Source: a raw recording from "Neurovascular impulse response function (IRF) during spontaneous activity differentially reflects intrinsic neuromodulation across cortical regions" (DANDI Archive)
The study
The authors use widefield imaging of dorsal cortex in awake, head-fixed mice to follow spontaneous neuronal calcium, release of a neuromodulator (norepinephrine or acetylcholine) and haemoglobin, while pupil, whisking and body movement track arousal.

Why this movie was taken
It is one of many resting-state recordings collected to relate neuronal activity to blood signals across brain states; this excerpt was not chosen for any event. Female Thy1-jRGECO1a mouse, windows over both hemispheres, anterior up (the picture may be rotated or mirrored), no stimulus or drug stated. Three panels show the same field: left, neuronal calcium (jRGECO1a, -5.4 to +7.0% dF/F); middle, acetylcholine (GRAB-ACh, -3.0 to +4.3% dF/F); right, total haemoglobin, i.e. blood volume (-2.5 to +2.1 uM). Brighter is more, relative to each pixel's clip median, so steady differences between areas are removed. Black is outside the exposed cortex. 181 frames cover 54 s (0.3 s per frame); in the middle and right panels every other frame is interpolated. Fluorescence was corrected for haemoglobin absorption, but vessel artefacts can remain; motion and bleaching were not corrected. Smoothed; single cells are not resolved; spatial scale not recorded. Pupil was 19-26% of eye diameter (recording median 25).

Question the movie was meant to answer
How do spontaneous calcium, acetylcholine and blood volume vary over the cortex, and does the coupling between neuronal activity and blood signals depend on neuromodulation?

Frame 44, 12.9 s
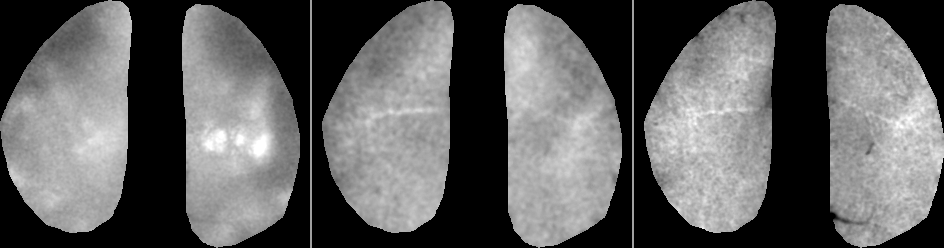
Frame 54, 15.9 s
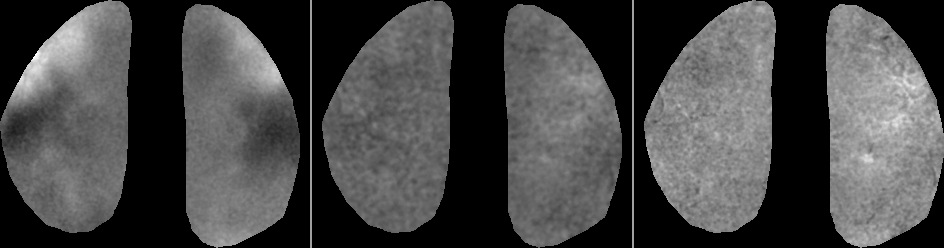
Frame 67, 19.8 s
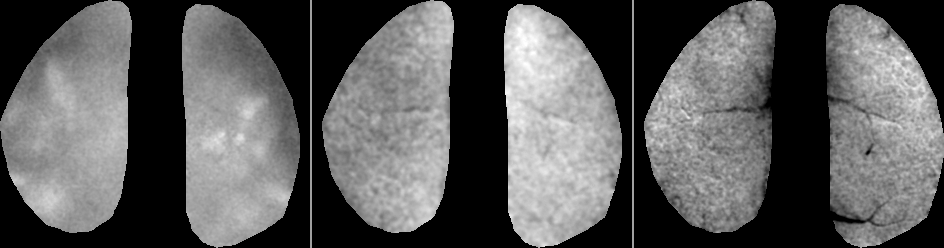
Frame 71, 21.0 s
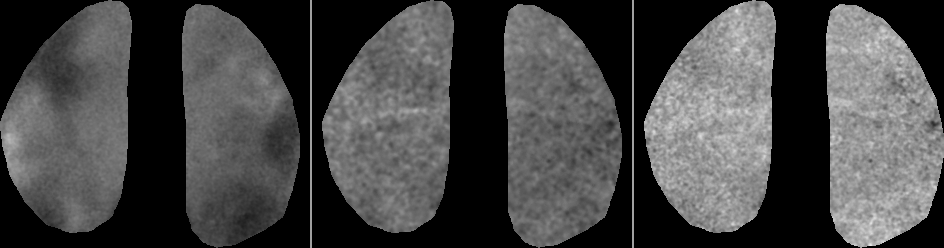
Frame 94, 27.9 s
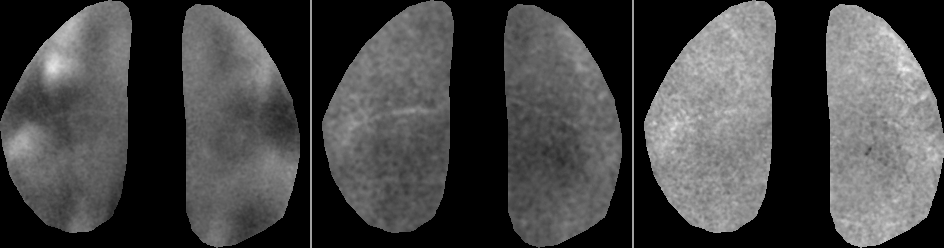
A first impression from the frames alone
The GRAB-ACh signal dips locally where calcium is in a trough, at least twice without a matching blood-volume dip. Seen: at 7.5 s acetylcholine is darker in lateral patches of both hemispheres that roughly overlie the calcium troughs, while haemoglobin is nearly even. At 12.3 s acetylcholine has small dark patches at the anterolateral sites on both sides, where calcium also has small troughs, and haemoglobin is again even. At 21.6 and 41.4 s the acetylcholine low in A is also deepest near the calcium trough, but haemoglobin is low there too. The notes treat acetylcholine as diffuse plus a haemoglobin imprint and do not explain local overlap with calcium. Inference: this could be (a) release or terminal control tied to local activity, (b) activity-linked green autofluorescence (flavoprotein) in the GRAB channel, (c) spectral bleed-through from jRGECO1a, or (d) correction error. Any of these affects the neuromodulation question. The 7.5 and 12.3 s acetylcholine frames are interpolated between measured samples.

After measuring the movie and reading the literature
Calcium-sensor light likely leaks into acetylcholine channel
The local dips in the acetylcholine picture are real in the images, but in all 11 hemispheres measured the channel carries an instant, scaled-down copy of the calcium picture, most likely calcium-sensor light leaking in rather than local acetylcholine release; the control that would prove this was not available.

The cause proposed here is inferred. The tests that would settle it (mutant sensor, calcium mice without GRAB, unmixing raw frames, separate HbO and HbR) could not be run.

Seen. The middle panel should show acetylcholine; the first reader saw it darken locally over calcium troughs. After aligning the panels (10-pixel offset) and using measured samples, 10 of 12 hemisphere-frames at the cited events show the overlap beyond chance with haemoglobin controlled; both failures are the right hemisphere at 12.0 and 12.6 s. Blood volume was near even around 7.5 s but fell at 12.0-12.6 s, so one of the two 'no blood dip' examples holds. Over the clip, partial correlation is 0.51/0.49, or 0.67/0.64 with strict detrending, above all surrogates.

It is not specific to troughs: peaks raise the signal by the same ratio. It recurs in all five other movies, in 11 of 11 hemispheres from four mice, more weakly in the one norepinephrine-sensor mouse.

Timing bears on cause. The coupling peaks at zero lag in 11 of 11 hemispheres, and the term 0.3 s later is only 0.07-0.27 of it, less than a simulated 0.5 s sensor tail in every one. A 0.2 s tail cannot be excluded everywhere. Blood volume instead lags calcium by about a second. Slow transmitter read-out and lagging flavoprotein fit poorly. Optical leakage fits well, and PMC11177117, from the same group, describes it: shared filters, jRGECO1a excited at 470 nm, 3-9% crosstalk, not corrected. I put leakage at about 80% for the local signal.

Against. Most ACh-mouse slopes (0.08-0.13 strict) exceed 3-9%; unequal baseline brightness might explain it but is not recorded. That paper saw over-correction at 5%. Hemisphere-mean slopes in mouse 211 are 0.33-0.67, so something else fast and global is present. The norepinephrine slope is about a third of the acetylcholine one. A small slow tail remains in ACh mice.

Could processing have made it? Interpolation did mislead at 7.5 and 12.3 s, and subtracting each pixel's median makes 'dip' relative. Smoothing spreads both channels but cannot create time-locked coupling that shifted surrogates lack. The authors' haemoglobin correction, applied to both fluorescence channels, could contribute and was only partly controlled. Each clip is 54 s of a 600 s recording, so rates elsewhere are unknown.

Consequence (inference), for these six excerpts only: fast local GRAB-calcium correlation should not be read as neuromodulator release without unmixing. The mechanism is known; only its size here is new.

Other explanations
Probabilities are for the main cause of the local coupling.

Local acetylcholine release or terminal control (8%). For: the system paper assumes strong physiological covariance; slope larger with ACh than NE sensor; small slow tail in ACh mice. Against: dominant term is instantaneous, faster than a 0.5 s tail in 11 of 11 hemispheres; same slope for troughs and peaks; present with GRAB-NE. Sensor kinetics paper was not open, so the expected tail is established knowledge, not read here.

Flavoprotein autofluorescence (3%). For: green, activity-linked. Against: expected to lag; a simulated 0.6 s lag peaks at 0.6 s, observed peak at 0. PMC5759369 shows it over seconds, without fine latency in the parts read.

Haemoglobin-correction error (5%). For: GRAB follows HbT at about 1% per uM in ACh mice, and HbO/HbR were not available. Against: calcium coupling survives HbT removal; HbT lags calcium by roughly 0.6-1.5 s with no zero-lag spike in the hemispheres printed.

Motion or illumination shared by both channels (4% locally; likelier for the global signal). Against: survives strict detrending. Not directly measured: no motion estimate was made.

Processing of this clip: see full report; it explains the poor overlap in interpolated frames, not the coupling of measured ones.

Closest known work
PMC11177117 (opened in part), nearest: apparently the same system and the same jRGECO1a + GRAB-ACh3.0 pair. Same: jRGECO1a signal in the 470-nm channel, 3-9%, uncorrected, judged by zero-lag cross-correlation. Differs: it judges the effect small and credits most correlation to physiology. Left as new: only the size and lag shape of the local coupling in six excerpts of this dandiset; the mechanism is theirs.
PMC5759369 (opened): activity-linked green flavoprotein signal in awake mice; other signal, seconds scale.
PMC10661869 (Lohani et al.) and PMC12611781 (Raut et al.): not open, leads only.
PMC6181368 (Thy1-jRGECO1a mice): seen in search, not opened.

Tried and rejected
A check used panels not corrected for the 10-px offset: discarded after a check. A check failed; rerun as a check. A check output was cut off before the NE mouse, and its looser detrending left tails (16137727 left: 0.099 then 0.034) and the -0.6 s term; a check repeats it strictly for all 11 hemispheres. First slope-map comparison (r 0.87) included vessels and midline with extreme or negative values; repeated without them (r 0.84). A single fixed ratio for local and global signals: rejected. Event-level claim for 12.3 s right hemisphere: not supported.

